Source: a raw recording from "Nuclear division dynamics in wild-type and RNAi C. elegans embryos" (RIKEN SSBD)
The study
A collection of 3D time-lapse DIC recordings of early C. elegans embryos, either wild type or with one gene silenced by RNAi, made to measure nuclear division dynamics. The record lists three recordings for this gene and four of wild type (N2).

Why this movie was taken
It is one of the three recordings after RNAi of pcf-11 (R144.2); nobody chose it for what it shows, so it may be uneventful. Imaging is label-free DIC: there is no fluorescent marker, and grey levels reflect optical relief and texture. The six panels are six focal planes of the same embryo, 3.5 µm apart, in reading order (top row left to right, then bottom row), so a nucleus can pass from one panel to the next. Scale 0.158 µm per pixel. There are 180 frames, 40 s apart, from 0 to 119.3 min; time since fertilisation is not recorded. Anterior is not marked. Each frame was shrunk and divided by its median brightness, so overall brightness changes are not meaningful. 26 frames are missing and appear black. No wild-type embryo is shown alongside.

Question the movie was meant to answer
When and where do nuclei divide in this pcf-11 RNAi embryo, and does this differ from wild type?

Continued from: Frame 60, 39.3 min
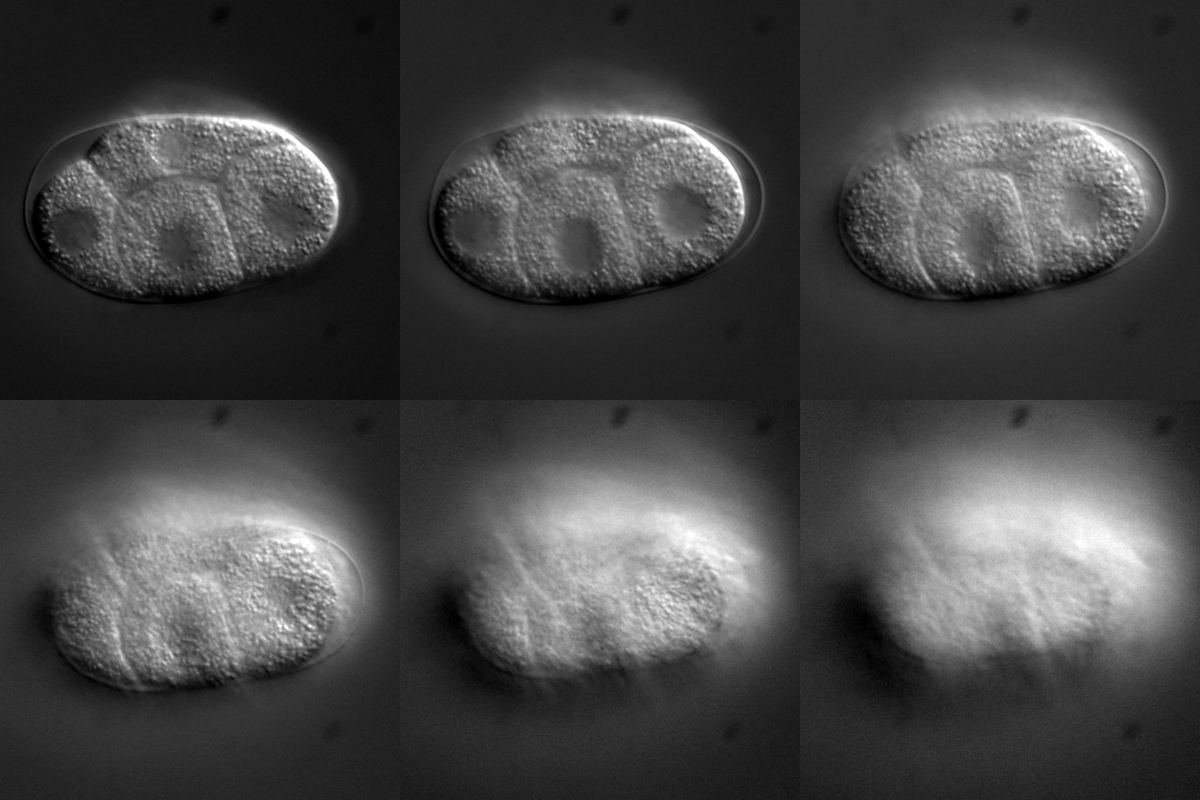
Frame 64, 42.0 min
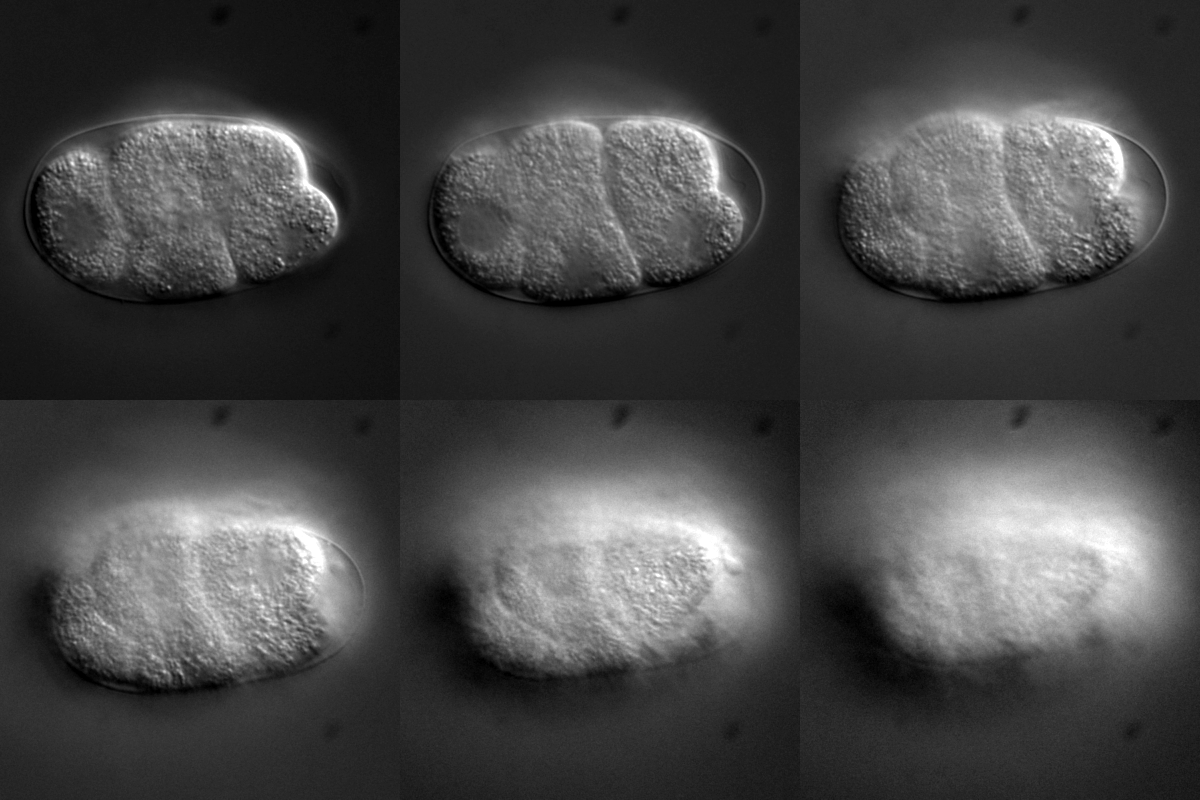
ABa and ABp have entered anaphase almost together, and ABa is beginning cytokinesis. Their nuclei shrink to irregular clear patches between 40.0 and 40.7 min, which fits envelope breakdown and a spindle seen nearly end-on. At 41.3 min both cells suddenly bulge ventrally in the deeper planes, while EMS still lies there in the shallowest. By 42.0 min they span the embryo in the middle planes, separated by one long boundary, and a furrow notches ABa's anterior side. ABp is elongated but shows no clear furrow.

The embryo has probably rolled about its long axis, carrying EMS toward the shallow side. In wild-type embryos under a coverslip, left–right AB elongation commonly causes this roll. Skewed elongation displacing EMS could contribute. P2, on the axis, keeps its place and smooth nucleus, so it still lags; EMS's state is unclear.

About 15 min separates the AB and ABa furrows, close to the preceding 16 min, so no slowing is evident.

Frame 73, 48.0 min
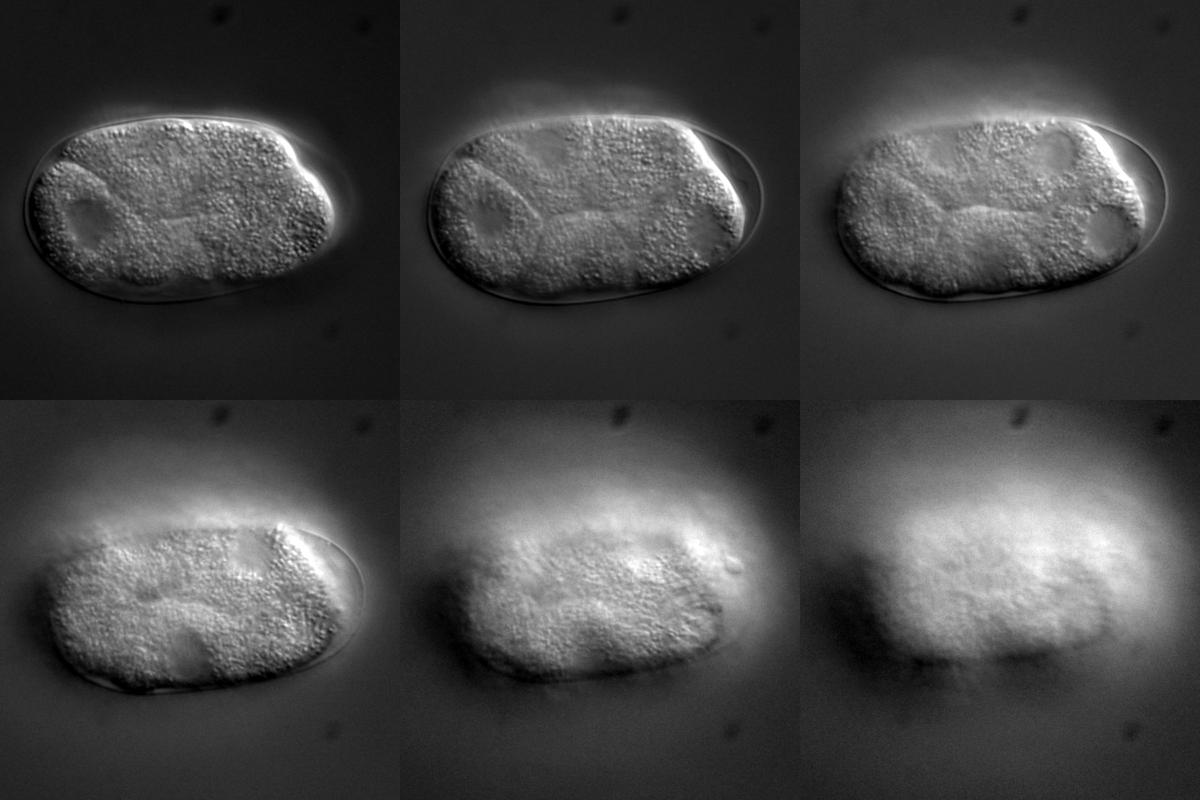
ABa and ABp have completed cytokinesis almost together, giving four AB granddaughters. ABa's notch deepens by 42.7 min, and by 44.0 min a new boundary along the long axis splits both cells, with ABp following within about 2 min. Nuclei re-form by 45.3 min and swell to about 5–6 µm by 48.0 min, while the notch flattens as the daughters relax and adhere.

The AB–AB boundary was already slanting at 42.0 min, and one daughter of each pair now lies about 6–7 µm anterior to its sister. In wild type, chiral actomyosin flows skew these divisions, placing the left daughters anteriorly. If EMS faces the viewer, the leading pair is on the embryo's left, so handedness is probably normal.

P2 lags: its nucleus is larger and still sharply outlined, and the cell now domes into its neighbours, possibly rounding for mitosis. EMS shows no clear furrow, though poor contrast may hide one. P2's lag, now over 6 min, is not clearly abnormal; the EMS and P2 furrows will decide.

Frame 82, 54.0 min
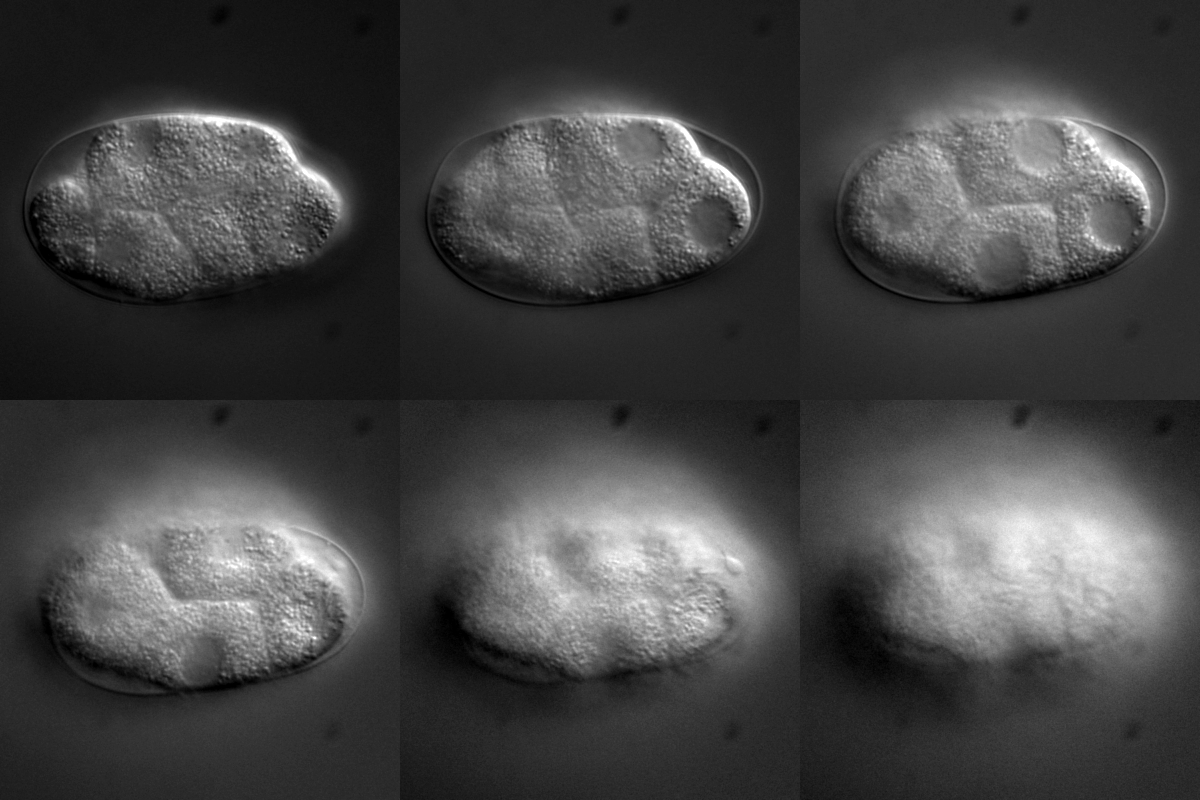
P2 goes through mitosis and divides, while the AB granddaughters remain in interphase. Its nucleus shrinks and loses its sharp edge by 49.3–50.0 min, fitting envelope breakdown and supporting the earlier suggestion of mitotic rounding. An elongated clear zone at 50.7 min is probably its spindle, and between 50.7 and 52.0 min a small yolky cell rounds off at the posterior pole. That is probably P3, leaving a larger, deeper sister, probably C, whose nuclear zone is clear by 52.0 min. Such an unequal split is expected when the germline precursor divides.

A shallower wedge-shaped cell beside P3 also shows a nucleus by 52.0 min and distinct contacts by 54.0 min. P2 can supply only two of these three posterior cells, so the wedge is probably E, which implies that EMS has divided unseen on the side nearest the viewer. The usual EMS-before-P2 order therefore cannot be timed.

P2's cytokinesis falls about 22 min after P1's, longer than AB's roughly 15 min cycle, as expected for the germline lineage. AB nuclei swell to about 7–8 µm, consistent with import and preparation for another mitosis. Deeper clefts beside the shell suggest rounding and repacking. No clear timing defect is evident.

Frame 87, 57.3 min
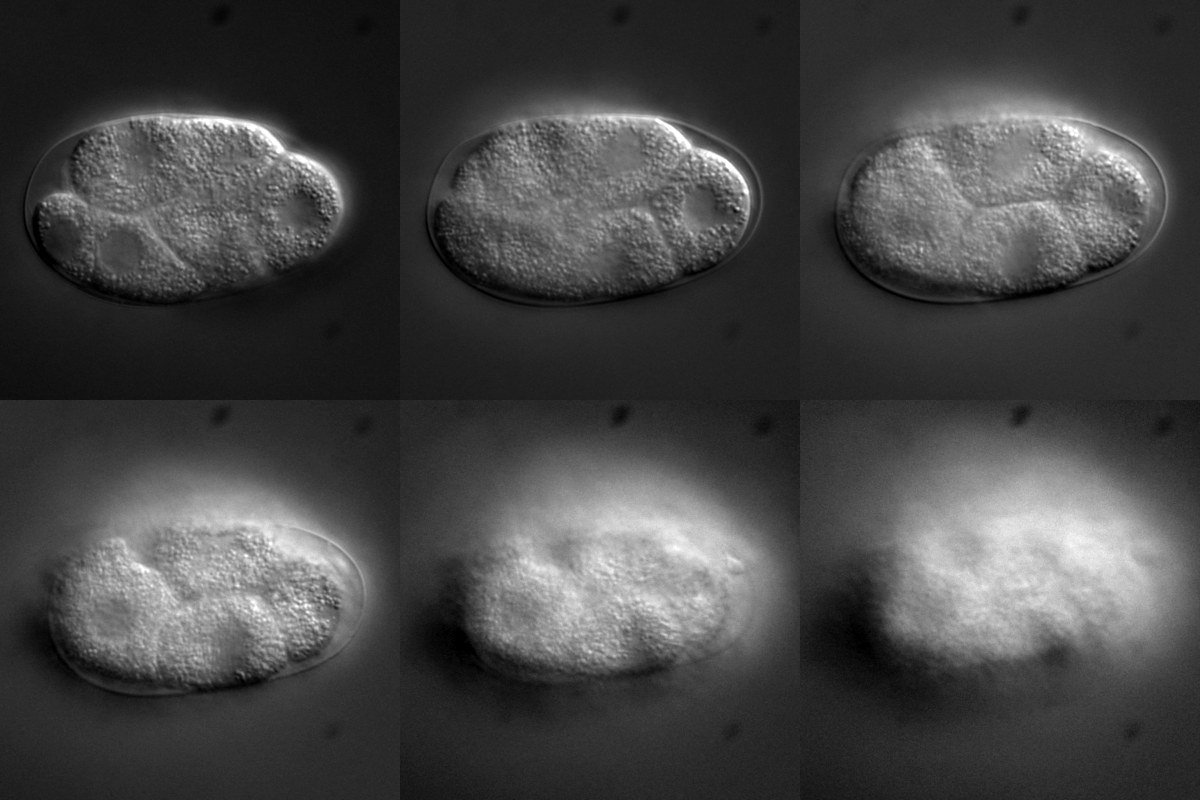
The four AB granddaughters are approaching their next mitosis, while the posterior cells look to be in interphase. Their large AB nuclei, sharply outlined at 54.0 min, fade or shrink: the dorsal and ventral ones become vague clear patches by 56.7–57.3 min, suggesting envelope breakdown near or under way, while the anterior one stays recognisable but smaller in outline. Corners between AB cells become curved as the cells round up. None shows a furrow, so the cycle already exceeds about 15 min, only modestly longer than before and not clearly abnormal.

Meanwhile the small cell at the posterior pole and the wedge-shaped cell beside it each show a smooth nucleus in the shallowest plane, clearest at 57.3 min. Separate nuclei in both support calling them P3 and E, with the larger deep cell as C. C's nucleus appears deeper as the anterior AB nucleus appears shallower; these opposite shifts suggest cell repacking rather than focus drift.

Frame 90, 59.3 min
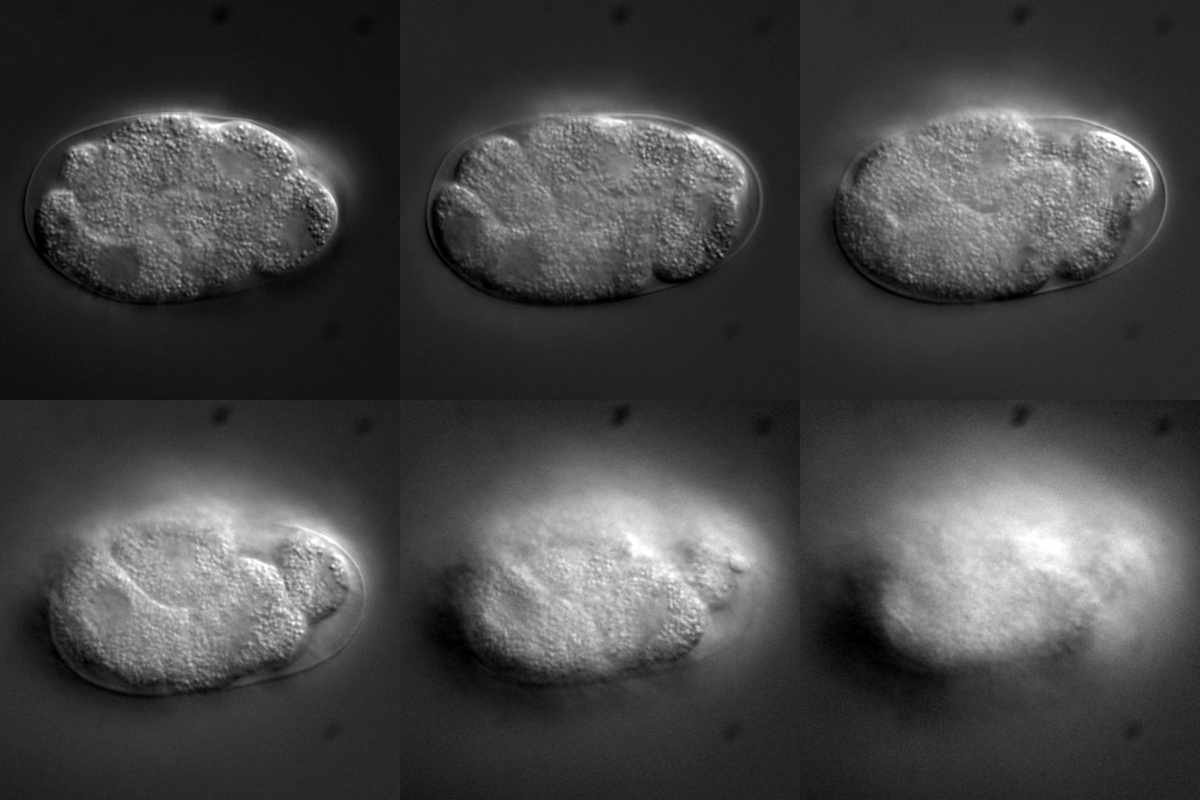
The four AB granddaughters have moved into anaphase nearly together, and some are starting cytokinesis. The anterior cell's nucleus is still recognisable at 58.0 min but not by 58.7 min, when that cell also spreads into deeper planes, as expected if its spindle elongates partly in depth. The dorsal cell's nuclear area becomes irregular, then elongated, over the same time.

By 59.3 min two clefts flank an anterior-dorsal lobe where there had been one, and another cleft sharpens ventrally near the anterior. At least one is probably a new furrow, although the old cell boundaries also deepen as cells round up. No daughter nuclei are clear yet. Furrowing about 17 min after ABa's is close to the previous cycle, so no marked slowing is evident.

The posterior lineages lag: P3 and E keep clear nuclear areas, and C's nuclear area only narrows, perhaps squeezed by its neighbours. A new lobe beside P3 could be displaced C or an AB daughter.

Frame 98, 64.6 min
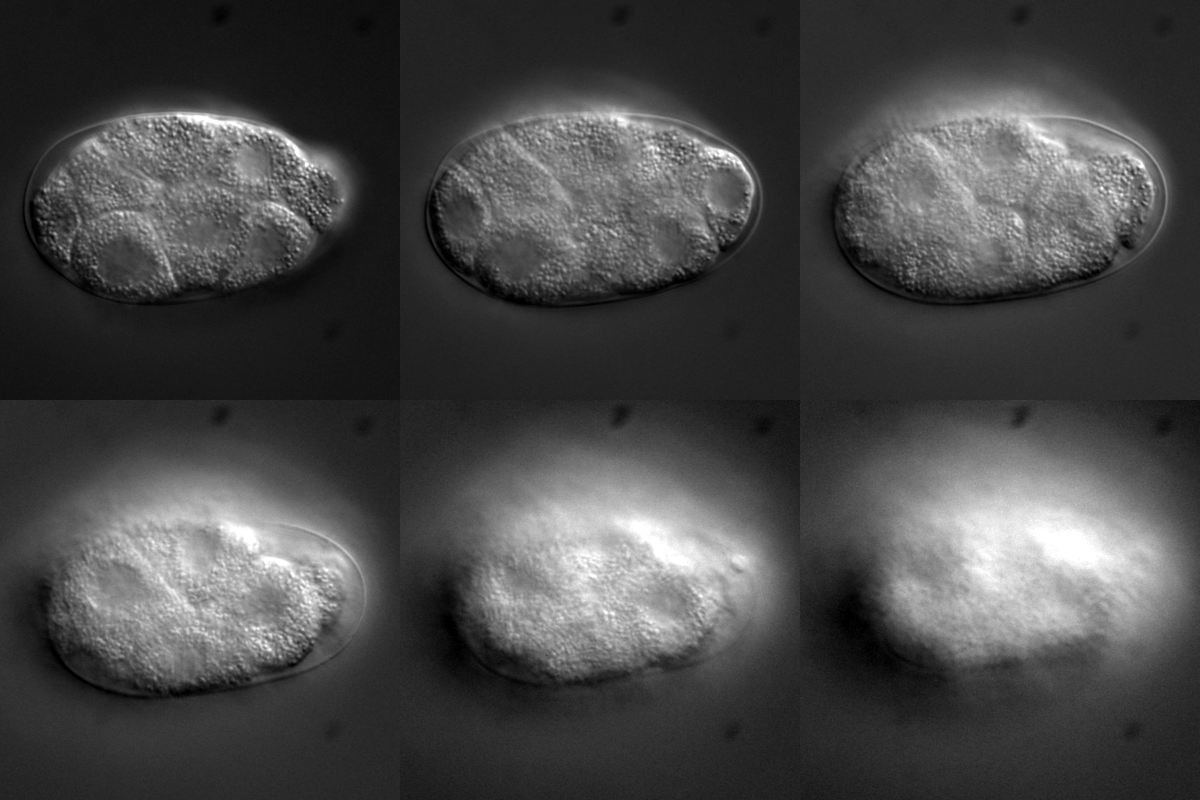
The AB lineage is completing its third round of division and returning to interphase. The clefts around the AB lobes stay deep through 60.0–61.3 min, then flatten, and smooth nuclei become clearer in several planes by 62.0–64.6 min, as expected when envelopes re-form and mitotic cortical tension falls. Not all eight daughters can be traced, so I cannot confirm perfect synchrony. At the anterior pole a cell withdraws from the deeper planes by 64.0 min as a clear round nucleus appears shallower, probably an AB daughter being repacked by its neighbours.

The likely E cell, shallow, ventral and next to P3, keeps its nucleus throughout while its neighbours divide. That nucleus swells from about 6–7 µm to about 8 µm by 64.6 min and the cell domes outward, suggesting that E is nearing mitosis, which in wild type follows the AB division by several minutes. A second domed cell lies farther anterior; its nuclear area was lost and regained with the AB mitosis, so it is more likely an AB daughter than MS, which remains unresolved.

P3 and C also keep their nuclei. Timing shows no clear defect.

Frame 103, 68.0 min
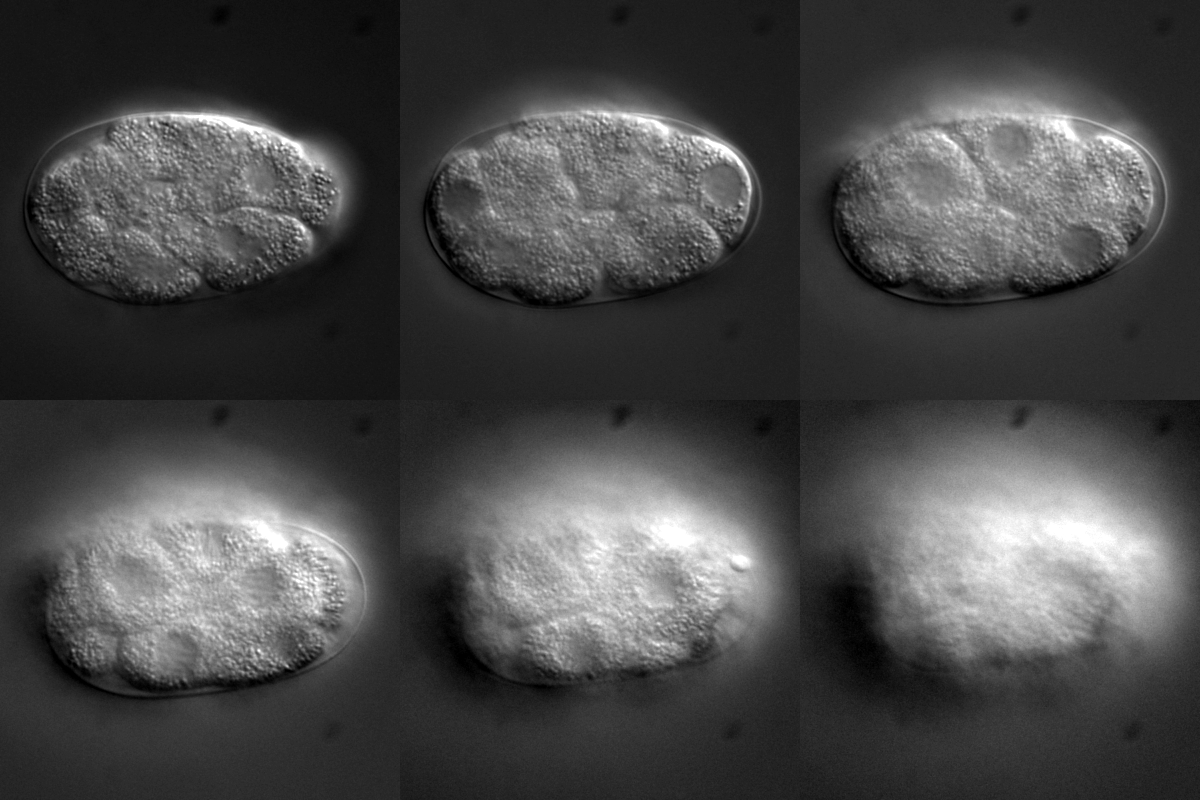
The likely E cell is now entering mitosis and starting to divide while the AB daughters stay in interphase, the order expected if endomesoderm follows AB. Its large nucleus stays sharply outlined until 66.0 min, then loses contrast by 66.6–67.3 min, suggesting envelope breakdown. The cell lengthens along the embryo and by 68.0 min is pinching into two lobes, about 41 min after AB's first furrow. A ventral cleft also opens between E and its anterior neighbour, as mitotic cortical tension peels their contact apart; this cleft lies on an old boundary, so it is not a furrow.

The anterior neighbour is less clear. It too elongates with a vague clear patch, while a smooth nucleus just beneath it becomes sharp. The shallow cell could be MS dividing alongside E, with an AB daughter below, although one sinking nucleus could look similar.

AB nuclei have sharpened in the deeper planes, and cells now fill more of the anterior shell at mid-depth, probably as the blastomeres relax, adhere and repack. P3 at the posterior pole and the large deep C cell keep smooth nuclei. Their lag is expected, and no timing defect is evident.

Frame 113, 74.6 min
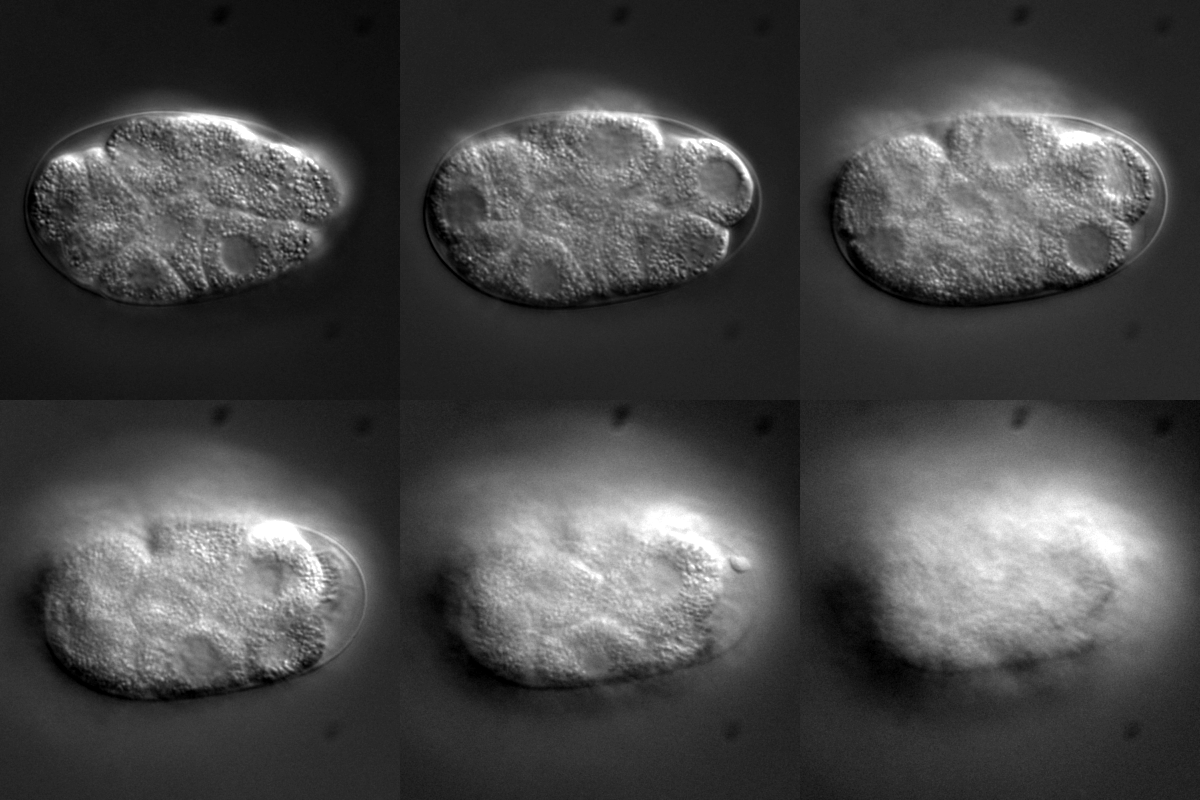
E completes its division and C follows, while the AB descendants stay in interphase. By 68.6 min a cleft fully separates two rounded daughters of the likely E cell, presumably Ea and Ep. Faint nuclei are visible in them by 69.3–71.3 min, and by 74.6 min Ea's is compact and smooth in a smaller ventral cell, with Ep's more posterior and slightly deeper. The ventral cleft closes meanwhile, fitting falling cortical tension and renewed adhesion. The shallow cell just anterior regains a nucleus by about 69 min, and a second shallow nucleus appears between it and Ea by 71.3–72.0 min; two new MS daughters would fit both.

The large deep dorsal-posterior cell, probably C, keeps its nucleus to 69.3 min and loses it by 71.3 min. At 72.6 min a deep cleft and a rounded inner cell show that it has divided, about 4 min after E and 21 min after P2's cytokinesis. That E-then-C order is expected, and the slower C cycle fits its P2 origin.

The main AB nuclei and P3's stay intact, while anterior cells round away from the shell, perhaps preparing for mitosis. No clear delay is evident.

